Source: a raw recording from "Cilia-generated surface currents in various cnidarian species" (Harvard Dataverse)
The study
The authors filmed live cnidarians of many groups (corals, anemones, octocorals, hydrozoans, jellyfish and others) after applying fluorescent beads, to trace any water movement along the body surface. There are usually three specimens or colonies per species; no treatments or controls are recorded.

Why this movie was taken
It is one of three Pseudoplexaura colonies in this survey. Pseudoplexaura is a gorgonian octocoral, with branches bearing retractile eight-tentacled polyps (general knowledge). A concentrated suspension of 63-75 µm beads was applied at an unrecorded time. This is magnified colour video under red fluorescence lighting. Beads are bright dots or clumps, and discs when out of focus; glow enlarges them. Cilia are not labelled and no tissue stain is recorded. Orientation and scale are unknown; other objects may be substrate, dish or tools. The round black border is the edge of the optics. The excerpt, chosen for a steady view, has 300 frames 0.1668 s apart, 37.0 to 86.9 s of a 159 s video (one frame in 5 kept). Beads can also move by sinking, leftover flow or animal movement, and can stick in mucus; whole-view shifts and focus or brightness changes can come from the camera.

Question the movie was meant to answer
Do beads at or near the colony surface move, and if so where, in what direction and how consistently?

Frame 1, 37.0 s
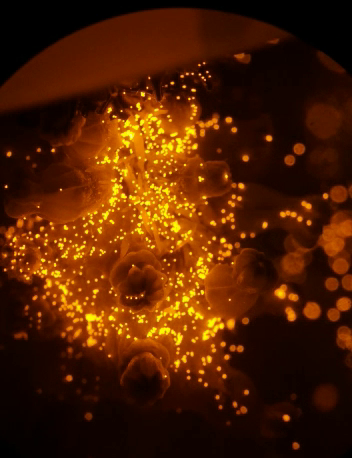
This is a fragment of a gorgonian colony, in which many small polyps arise from a shared tissue, the coenenchyme. In octocorals generally, each polyp has eight tentacles around a mouth, and a strongly ciliated groove in its pharynx, the siphonoglyph, drives water into the gut, which connects to neighbouring polyps through internal canals. Outer epithelia may also carry cilia and mucus that move or trap particles. How far this species moves water along its outer surface is what the beads are meant to test: steady, directed transport along tissue would suggest ciliary flow, whereas sinking, leftover currents and polyp movement should leave different patterns.

Several polyps appear partly closed or contracted: two near the lower part of the colony show rounded, lobed crowns, probably folded tentacles or the scalloped rim around them, and another beside them is a smooth, swollen dome with faint lines that may mark internal partitions. Beads crowd the coenenchyme between polyps, while the polyp walls carry few, apart from a short row inside one crown. That pattern could reflect settling into low ground, mucus adhesion or clearance from the polyps. Blurred beads beside the colony lie at another depth. One frame cannot show whether any are moving.

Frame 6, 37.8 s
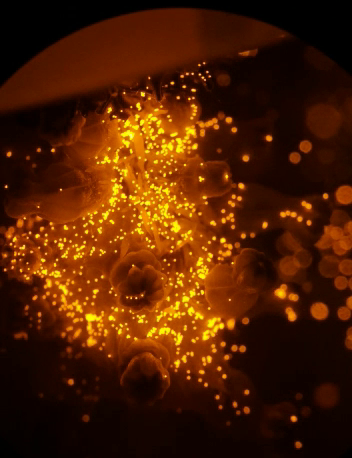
The colony surface holds its beads in place over this 0.8 s, while the water beside it is moving. Beads on the coenenchyme keep the same arrangement, and the short row inside the central polyp's crown has not shifted. The polyps keep their shape too, so no visible contraction or expansion is stirring the water. Mucus adhesion or simple settling could hold these large beads; any surface ciliary flow is too weak or too slow to displace them detectably here.

Several blurred beads beside the colony drift together away from it, passing small in-focus chains that stay put. Those chains probably rest on substrate, faint tissue or mucus. Because only some beads move, a shift of the whole view cannot explain the drift. A few beads below the colony also shift, not all the same way. The moving beads lie off the focal plane, so leftover current or wider circulation is at least as likely as cilia.

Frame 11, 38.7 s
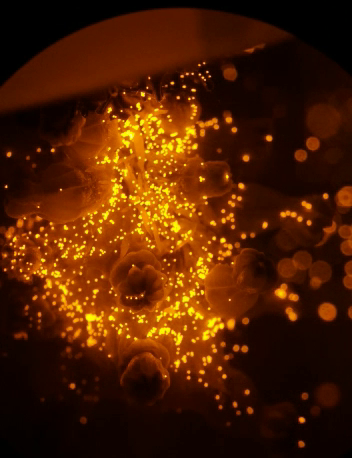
The colony surface still grips its beads, while water farther out circulates past it. Beads on the coenenchyme and in the central polyp's crown keep their places, and no polyp visibly opens or closes, so neither detectable ciliary transport nor polyp pumping appears over this 0.9 s.

Beyond the colony, most loose beads continue away from it, but not as one stream: those higher up also rise across the view, while a strongly blurred one beside the swollen polyp moves back toward the colony as a smaller neighbour heads outward. Opposing motion at what are probably different depths suggests shear or slow recirculation. A crescent stands just beyond the tip of the faint, extended form that carries the stationary chain. It is about as bright and as wide as the blurred beads around it, so it is probably one of them, partly hidden by translucent tissue.

Below the colony, a few beads near its edge creep outward while those farther away travel faster. Drag near stationary tissue could produce that gradient, so leftover flow remains a simpler explanation than cilia.

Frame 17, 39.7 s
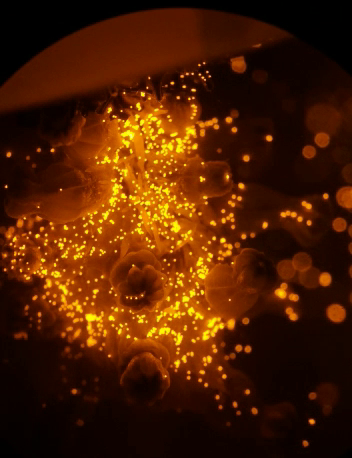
The colony keeps its surface beads in place for another second, and its polyps do not visibly open, close or bend. The short row in the central crown and the beads between polyps stay put, so pumping and any detectable surface ciliary transport remain absent here.

Surrounding water continues its slow outward flow. Loose beads above still rise as they leave, and those below the colony again travel faster at most positions farther out, though the lowest one lags, probably at another depth. Beside the swollen polyp, the strongly blurred bead still returns toward the colony while the smaller one brightens and passes outward, so opposing layers persist. This steadiness favours a lasting circulation, but not a ciliary source.

The crescent beyond the faint, extended form fills out into a round, blurred disc as it moves outward. Water is therefore probably carrying a bead out from behind that translucent tissue, whose edge had blocked part of its light.

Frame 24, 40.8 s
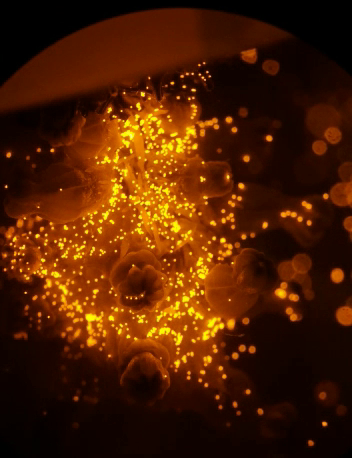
The colony is changing slowly at two places. The blunt upper polyp has lengthened by about 25 µm since the start (taking touching beads as about 70 µm apart), with beads on its tip, shoulder and wall all moving outward, so the polyp itself is probably extending or tilting. At the lower edge beside the swollen polyp, a bead has parted from the margin and follows two others outward, so some of the beads in the stream below probably come off the colony. Elsewhere the coenenchyme and the central crown hold their beads in place.

The surrounding water shows a broader pattern: beads above move up and outward, those alongside move mainly outward, and a few off the lower opposite side descend. This looks partly like flow fanning away from the colony, which local circulation or thermal convection could produce; ciliary pumping is possible. Next to the swollen polyp, one blurred bead creeps back toward the colony while its two neighbours barely move, so return flow is slow and confined to certain depths.

A thin filament becomes visible near the colony's lower edge; it could be mucus or drifting debris.

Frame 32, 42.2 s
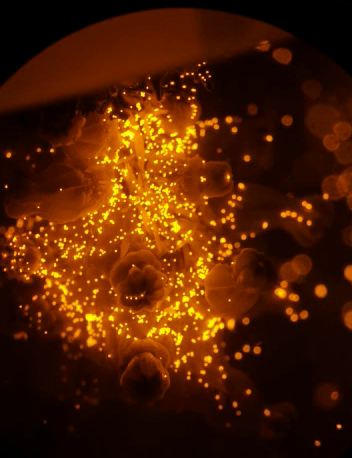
The colony lets some beads creep along its lower flanks. Since the start, several there have moved outward by up to half a bead width, as has one at the swollen polyp's base, while those across the upper and middle coenenchyme hold still. Sliding, mucus transport or cilia could do this. The blunt upper polyp keeps lengthening, by about 30 µm in all.

Faint specks much smaller than the beads cross the face of the colony toward its lower end at 0.1 mm/s or more, so water is moving there even where beads are held.

Around the colony, beads below move faster farther out, and those above rise as they leave. Beside the swollen polyp, a dim bead brightens as it moves outward, probably emerging from behind translucent tissue. Its two large blurred neighbours nearly stall, weakening the evidence for steady return flow there. Farther out, however, another strongly blurred bead rises and drifts slightly back toward the colony, so layered motion persists.

Off the opposite margin, a few beads descend, through sinking, circulation or both. The filament drifts outward and down, so it was not anchored mucus.

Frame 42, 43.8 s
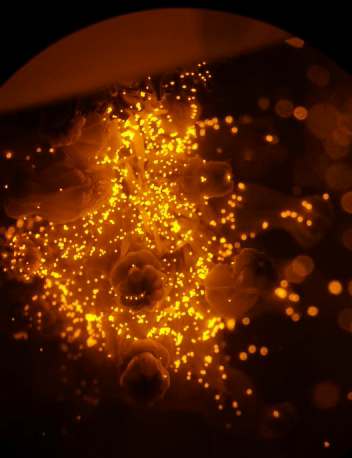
Water keeps fanning around the colony and also runs over its face: faint specks there head toward the lower end and the lower flanks at roughly 0.1 mm/s. Beads on the upper and middle coenenchyme and in the central crown do not follow, so settling or mucus probably holds them. Loose beads above travel up and outward, those below mostly outward, and a few off the opposite lower side descend.

Below the colony, a small, sharper bead crosses a large, blurred one that scarcely moves, the clearest sign yet that water at different depths moves at different speeds. A bead nearest the tissue there also barely advances, while others farther out cover a bead width or more, again consistent with drag at a stationary surface. The two blurred beads beside the swollen polyp hardly move and no longer support return flow.

Near the upper polyp, which is still lengthening slightly, one bead fades and blurs with little sideways travel, so it probably moved in depth, perhaps behind translucent tissue. Such motion adds to the circulation picture but identifies no ciliary source.

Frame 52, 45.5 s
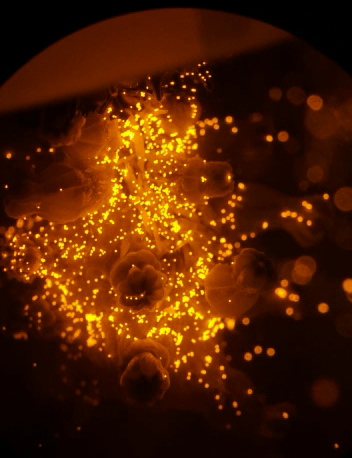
Water keeps spreading away from the colony and sweeping over it, as specks again cross its face toward the lower end. The colony shows no contraction, and beads on the upper coenenchyme and in the central crown stay put, though some on the lower flanks continue their slow outward creep. Above the colony, a moving bead slides clear of another that it had overlapped and that stays put. The stationary one is probably resting on, or stuck to, faint tissue or mucus, with flow passing at another depth.

Loose beads below the colony advance faster farther out, while one near the tissue barely moves. Using touching beads as a rough ruler, the faster ones there travel at about 0.06-0.09 mm/s. Off the opposite lower margin, beads descend and some also move outward, so sinking alone does not explain them. Farther out, a large blurred bead rises and drifts slightly back toward the colony, which again suggests layered recirculation.

Cilia could contribute to this flow, but leftover or thermal circulation remains at least as plausible, because nothing here identifies the driver.

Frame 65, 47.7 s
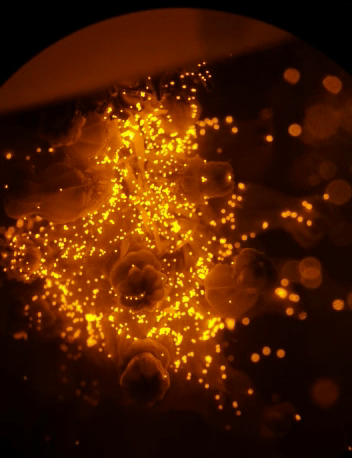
The lowest polyp now shows a sudden surface movement. A bead on its wall brightens near 45.8 s and, between about 46.2 and 47.5 s, slips roughly 55 µm along the wall while the polyp and a second bead on its rim hold still. Near-surface flow, release from mucus or sliding could move it; the movie does not separate them. Beads on the upper coenenchyme and the row in the central crown hold position.

The surrounding water keeps up its fanning flow, and specks keep crossing the colony toward its lower end. Above, loose beads advance evenly without visible pulses, giving no sign that rhythmic polyp pumping drives them. Smooth flow would still fit either ciliary beating or a background current.

Of three neighbouring loose beads below the colony, the one nearest the tissue moves least and the outermost most, as drag would predict, though a strongly blurred bead nearby barely moves, so depth matters too. The two large blurred beads beside the swollen polyp now creep outward, while another farther out drifts back toward the colony. With gravity's direction unknown, "rising" and "descending" mean direction across the view only. These diverging paths cannot all be sinking.

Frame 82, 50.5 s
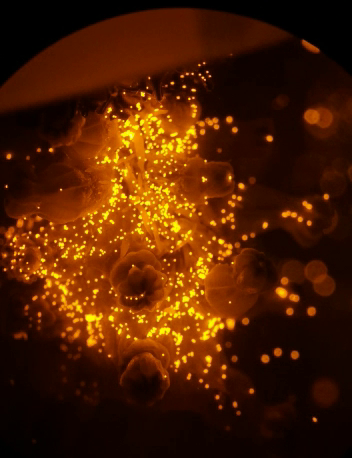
The colony's slow surface creep is now plain. Since the start, a bead at the swollen polyp's base has crept more than a bead width toward the lower edge, one on that polyp's wall about half as far, and several on both lower flanks have crept outward by up to a bead width or so. Most coenenchyme beads and the central crown's row stay fixed, and no polyp contracts. At the lower margin, two beads are edging off into the water, so creep there probably ends in loss from the colony.

Next to the blunt upper polyp, a bead emerges as a sliver beside its bead-marked tip and becomes a dim disc, then creeps outward. A curved outline also appears at the end of the faint form holding the stationary chain. Both support translucent tissue partly hiding or bending light from passing beads.

Farther above, beads leave up and outward, while a large blurred one still drifts toward the colony. The paired blurred beads beside the swollen polyp separate as they move outward, the lower one faster, probably because depth-dependent flow shears them apart. Background recirculation still explains this without requiring cilia.

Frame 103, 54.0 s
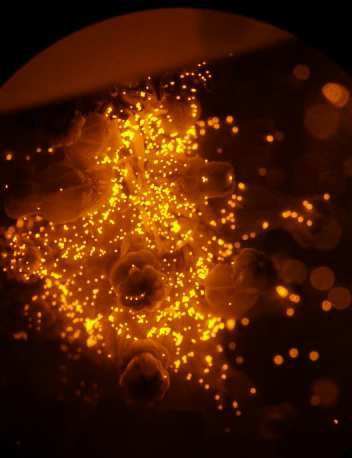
A raft of beads on the lower flank opposite the swollen polyp slumps. Between about 51 and 54 s the clump shifts toward the colony edge by roughly a bead diameter and folds into a compact mass, while the coenenchyme around it stays still. The beads move together, as if stuck by mucus or to one another; the pull could be gravity, mucus flow or cilia. The upper coenenchyme and central crown keep their beads, and no polyp contracts.

The surrounding water keeps fanning outward. The bead that emerged beside the blunt upper polyp moves steadily up and outward, and a dim one farther above travels more than twice as far, which fits drag near tissue, although depth may differ. Beside the swollen polyp, two strongly blurred beads move outward and down while a sharper one moves outward and up, probably in different water layers. Below the colony, the row of three again moves faster with distance. The large blurred bead above nearly stalls, so return flow there was not lasting.

The curved outline at the end of the faint form fills into a blurred disc, so a bead is probably moving out past that form's tip.

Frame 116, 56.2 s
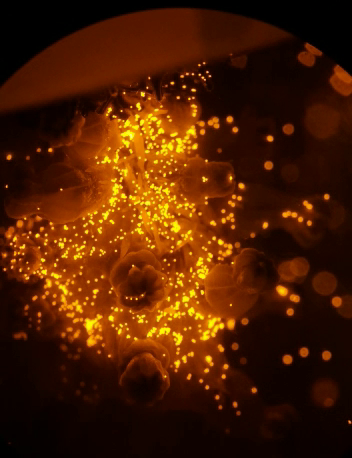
Water keeps spreading outward around the colony for another 2.2 s, and its source near the lower edge is clearer. Two beads just off that margin, which had lain beside it earlier, are now separating from the tissue, the upper one brightening as it goes, so some of the loose beads below come from the colony's own flank. The flank's slumped clump has settled, most coenenchyme beads and the central crown's row are fixed, and no polyp contracts.

Several loose beads above brighten as they travel up and outward without becoming much sharper, including the one that emerged beside the blunt upper polyp. Beyond that polyp a large dim disc appears within 0.4 s, then moves slowly the same way. These beads are probably leaving shade cast by the colony or another object, so their appearance does not mean that polyps expelled them.

Below the colony, the row of three advances, its outermost fastest, while a sharper bead crosses an almost stationary blurred one, so speed also depends on depth. A faint bead off the opposite lower side travels outward too, extending the fan. The large blurred bead above stays nearly stalled. Background circulation remains at least as plausible as cilia.

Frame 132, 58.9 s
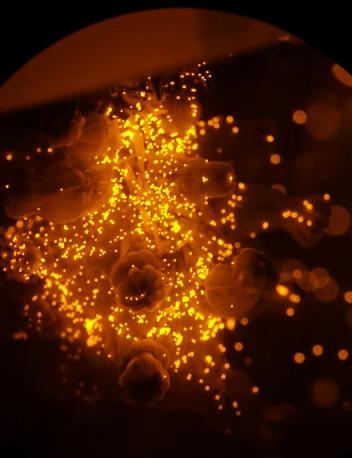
The colony holds most of its surface beads while water fans away from it and specks cross its face toward the lower end and sides. Creep along the lower flanks continues, and the bead on the swollen polyp moves about half a bead width down its wall in this 2.7 s. Below the colony, the row of three again gains speed with distance, and beads nearer the tissue barely advance.

Beside the swollen polyp, the blurred pair moves outward and down, catching up with a slower disc ahead. Behind them more beads appear next to the polyp's dark crown, including a small, sharper one that moves outward quickly. The polyp could be expelling water, but its crown does not contract and no bead is seen leaving the mouth, so passage from behind the polyp is at least as likely.

Farther out, the large dim disc brightens as it drifts, and a stationary, scalloped edge cuts across it. The faint form there is therefore probably an extended polyp with a lobed crown, and the fixed chain probably rests on it.

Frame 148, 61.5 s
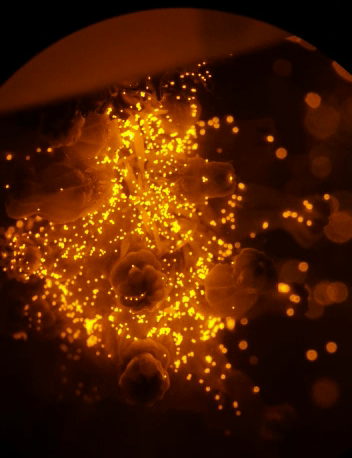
The colony shows no polyp contraction or pumping pulse, and its upper and middle coenenchyme and central crown keep their beads, while the lower flanks go on losing ground to slow outward creep. Loose beads keep fanning outward. Below the colony, the bead near the tissue again scarcely moves while those farther out advance several times as far. A dim bead appears high above and leaves up and outward.

Beyond the swollen polyp, a crescent widens gradually into part of a blurred disc along a fixed, curved edge, and a second sliver emerges beside the extended polyp's lobed crown above. The bright group near the first edge probably rests on another faint, extended polyp; its largest clump starts to roll, shifting by about half a bead width while its neighbours stay put. These emergences favour beads drifting out from behind polyps over expulsion by the swollen one, though a feeble outflow remains possible.

The sharper bead beside that polyp moves outward and up, while the blurred ones move outward and down, so the layers still differ. Background circulation remains sufficient to explain the flow.

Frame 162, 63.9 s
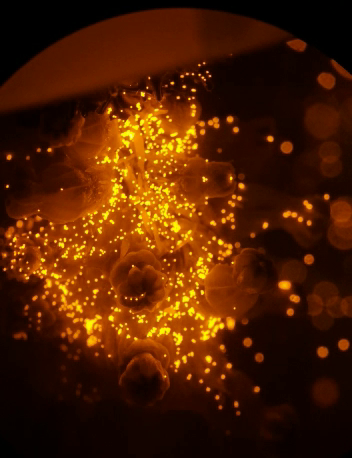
Water keeps delivering loose beads from behind extended polyps into the outward-spreading flow. A second dim disc now creeps out beside the tip of the blunt upper polyp, where one emerged earlier. The sliver beside the lobed crown fills steadily into a nearly whole disc, and two more discs appear beyond the swollen polyp. Repeated emergence at several polyps' edges, without contraction, strengthens the case for passage behind tissue over expulsion by one polyp, though the hidden paths leave weak outflow possible.

The colony's surface is not wholly still. The clump in the fixed group beyond the swollen polyp swings level by about 63 s, one bead slides slowly down the wall of the large polyp on the opposite side, and flank beads keep creeping outward. The upper coenenchyme holds its beads.

Beyond the lobed crown, the emerging disc moves outward while its neighbour moves mainly downward. The blurred group near the swollen polyp also heads outward and down, as the sharper bead there rises outward, so the fan persists. High above, a dim bead brightens early while keeping its course, probably leaving shade. Nothing links this flow to surface cilia.

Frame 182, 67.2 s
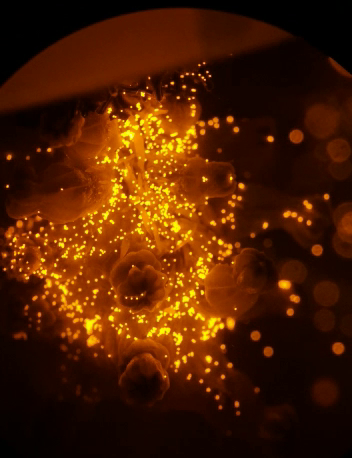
A bead resting beneath the swollen polyp's rounded edge fades from one side, narrows to a crescent and disappears by about 66.7 s. The polyp wall does not move and the bead hardly shifts sideways, so it probably sinks or moves in depth behind translucent tissue, though fading in shade is possible. This shows that polyps can hide beads without contracting, but not that a current carried this one there. A faint bead just above the dark crown creeps upward.

Loose beads below the colony still move outward and up, with the one farther out travelling faster than the pair nearer the tissue. Both of that pair began at the colony's lower edge, so they record beads lost from the flank. Above, beads rise as they leave. Beyond the swollen polyp, one blurred disc moves outward and down past another that hardly shifts, so layers remain distinct.

Most coenenchyme beads hold position, no polyp visibly contracts, and specks still cross the face toward the lower end. The lower flanks and the wall of the large polyp on the opposite side still carry slowly creeping beads; background circulation needs no ciliary drive.

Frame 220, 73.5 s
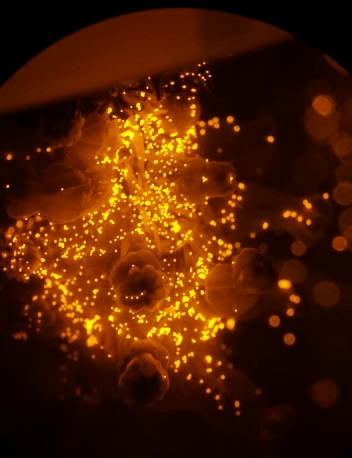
Several polyps make small movements of their own during this longer interval. Near 67-68 s the row in the central crown shifts by about 15-20 µm, a fraction of a bead width, with other beads on that crown moving less, probably as the folded tentacles adjust. The lobed polyp's outer beads begin to draw slightly toward the colony. No polyp contracts.

On the flank below the swollen polyp, a bead creeps about 40 µm outward in 6.3 s. On the large polyp opposite, the sliding bead reaches the lower fold of the wall. Most coenenchyme beads stay fixed, so transport is local and slow.

The surrounding water keeps fanning outward without pulses, and specks stream down the colony's face at about 0.1 mm/s. A bead above climbs steadily up and outward at a similar speed. Below, the pair shed from the flank moves more slowly, while a farther bead outpaces it and leaves the view. Two large blurred discs beyond the swollen polyp hardly move, so they lie in slack water or rest on something out of focus.

New discs brighten beyond the swollen polyp's dark crown and the lobed crown, then drift outward, probably from shade or from behind tissue.

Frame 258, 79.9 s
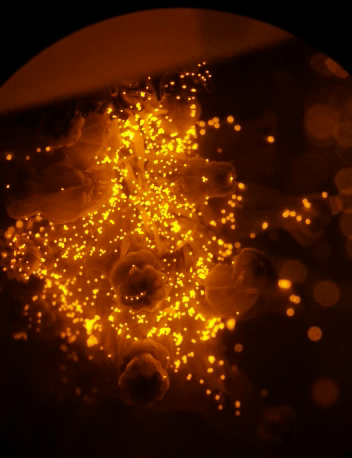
The lobed polyp is slowly drawing in. Its outermost bead moves about 20 µm toward and up along the colony, and the other beads on its crown shift less in the same direction, while the isolated bead above holds still. A shared shift that grows toward the tip suggests the polyp is bending or shortening, not that water carries one bead. The beads on the swollen polyp and the lower flanks creep on outward; most coenenchyme beads and the central crown's row move little.

Surrounding water keeps fanning outward. A large bead high above leaves up and outward past a blurred disc that barely moves. Below the swollen polyp, the two beads shed from the lower flank now part company. One drifts outward freely. The other reaches the fixed group, is cut to a crescent by a curved edge and vanishes by about 78 s, so it is probably passing behind the translucent tip of the polyp that bears the group rather than sticking to it. Such steady flow still requires no ciliary drive.

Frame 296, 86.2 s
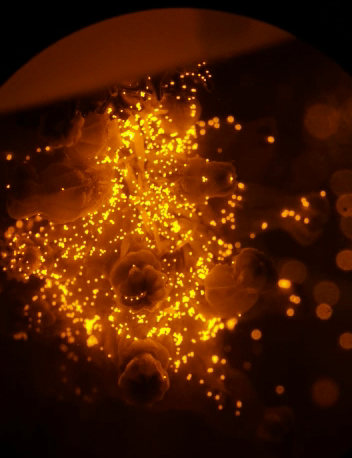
The bead hidden behind the faint polyp beyond the swollen one probably comes out again. A crescent appears on the far side of the fixed group near 82 s and fills to a disc within about 2 s. The gap of some 5 s matches the hidden bead's speed before and after, about 0.05 mm/s, and no polyp contracts. A bead shed from the lower flank has thus probably been followed into open water behind an extended polyp.

The lobed polyp keeps bending or shortening: its outer bead moves nearly 30 µm more toward the colony, inner ones less. At the swollen polyp's lower margin, the small, sharp bead creeps on outward and down by about 40 µm. Sliding, mucus transport or flow close to the tissue could explain it.

Most coenenchyme beads and the central crown's row hold position, while beads on the lower flanks creep outward and a few more leave the edge. A disc farther out moves outward and down, while one below the swollen polyp moves outward and up. That converging pair shows the flow is not a simple fan everywhere, and background circulation still suffices.

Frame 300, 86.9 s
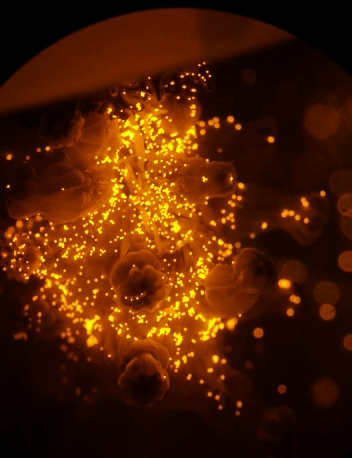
The colony ends the excerpt with no sudden change. Over this 0.7 s, beads on the coenenchyme and in the central crown stay put and no polyp changes posture. The lobed polyp's slow shift and the creep of beads at the swollen polyp's margin and on the lower flanks are too small to see on this timescale.

The surrounding water keeps moving. Below the swollen polyp a bead travels smoothly outward and up, while discs farther out move outward and slightly down, past large blurred discs that hardly shift. Near the colony's upper end a dim disc brightens within about half a second, probably leaving shade.

Across these 50 s, motion was fast in the water and slow on the tissue. Water ran past and over the colony at roughly 0.1 mm/s, while beads on both lower flanks crept outward at a few µm/s and some left the edge; most others stayed fixed. Background circulation is enough to explain the water, and sliding or mucus could explain the creep. Without a colony-free control, a ciliary contribution to either cannot be excluded.

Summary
This gorgonian fragment carries many polyps on shared coenenchyme, which held most of its beads in place from 37.0 to 86.9 s, through settling, mucus adhesion or both. Around it, loose beads moved smoothly and without pulses, mostly outward, at roughly 0.1 mm/s when fast; some paths reversed or converged, and speed varied with position and depth. Faint specks, much smaller than the beads, show that water also streamed across the colony's face, from its upper end toward its lower end and sides, at about 0.1-0.15 mm/s throughout.

The surface moved far more slowly. On both lower flanks beads crept outward at about 1-7 µm/s, a raft of them slumped at 51-54 s, and several went over the lower edge and joined the stream. One was probably followed from the edge, behind an extended polyp (about 76-82 s) and out again. The blunt upper polyp lengthened by about 70 µm, mostly before 54 s, while the lobed polyp drew in from about 67 s. Fast contraction never appears.

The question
Yes, in two ways. In the water, motion is persistent: down the face of the colony (52 of 55 speck tracks head toward the lower end, in every part of the excerpt), up and outward above it, outward and variably up or down beside and below it, and downward then outward off the opposite flank. On the tissue, motion is local but consistent: roughly a quarter to a third of the tracked beads on the two lower flanks moved more than half a bead width, essentially all outward, against about 3% on the upper and middle coenenchyme. Beads also crept along the walls of at least three polyps. The movie cannot identify the driver. Two other colonies filmed the same way also have directed drift, but in different directions, and in one it continues in open water beyond the colony. That favours circulation in the dish over a stream fixed to the colony's anatomy, though depth is unresolved and there is no colony-free control.

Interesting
First, beads stay put beneath moving water, except where they creep and drop off the lower flanks. This could be passive shedding by gravity and drag, or slow mucus or ciliary clearance. I am confident of the motion, but not the cause. In the stony coral Porites, cilia make vortices 200-500 µm across near the tissue, and arresting them leaves smooth parallel flow (PMC7200650). The specks here follow smooth paths, but may pass above such a layer. Smaller beads, changed colony orientation and reversible ciliary arrest would separate these.

Second, neighbouring polyps change length slowly and independently: the blunt one advances, slowing as it goes, while the lobed one first holds and then draws back. This could mean local muscle or hydrostatic control without colony-wide withdrawal. I am confident of the shifts, though tilting could mimic them. Longer side-view time-lapse, with and without a muscle relaxant, would test this.

Third, one bead creeps nearly four bead widths along the swollen polyp in 50 s, about 5 µm/s, while the polyp's outline does not change. Polyp walls carry few beads while coenenchyme is crowded, so walls may shed particles this way, or beads may simply settle into low ground. Filming from bead application, with mucus staining and dead-colony controls, would help.

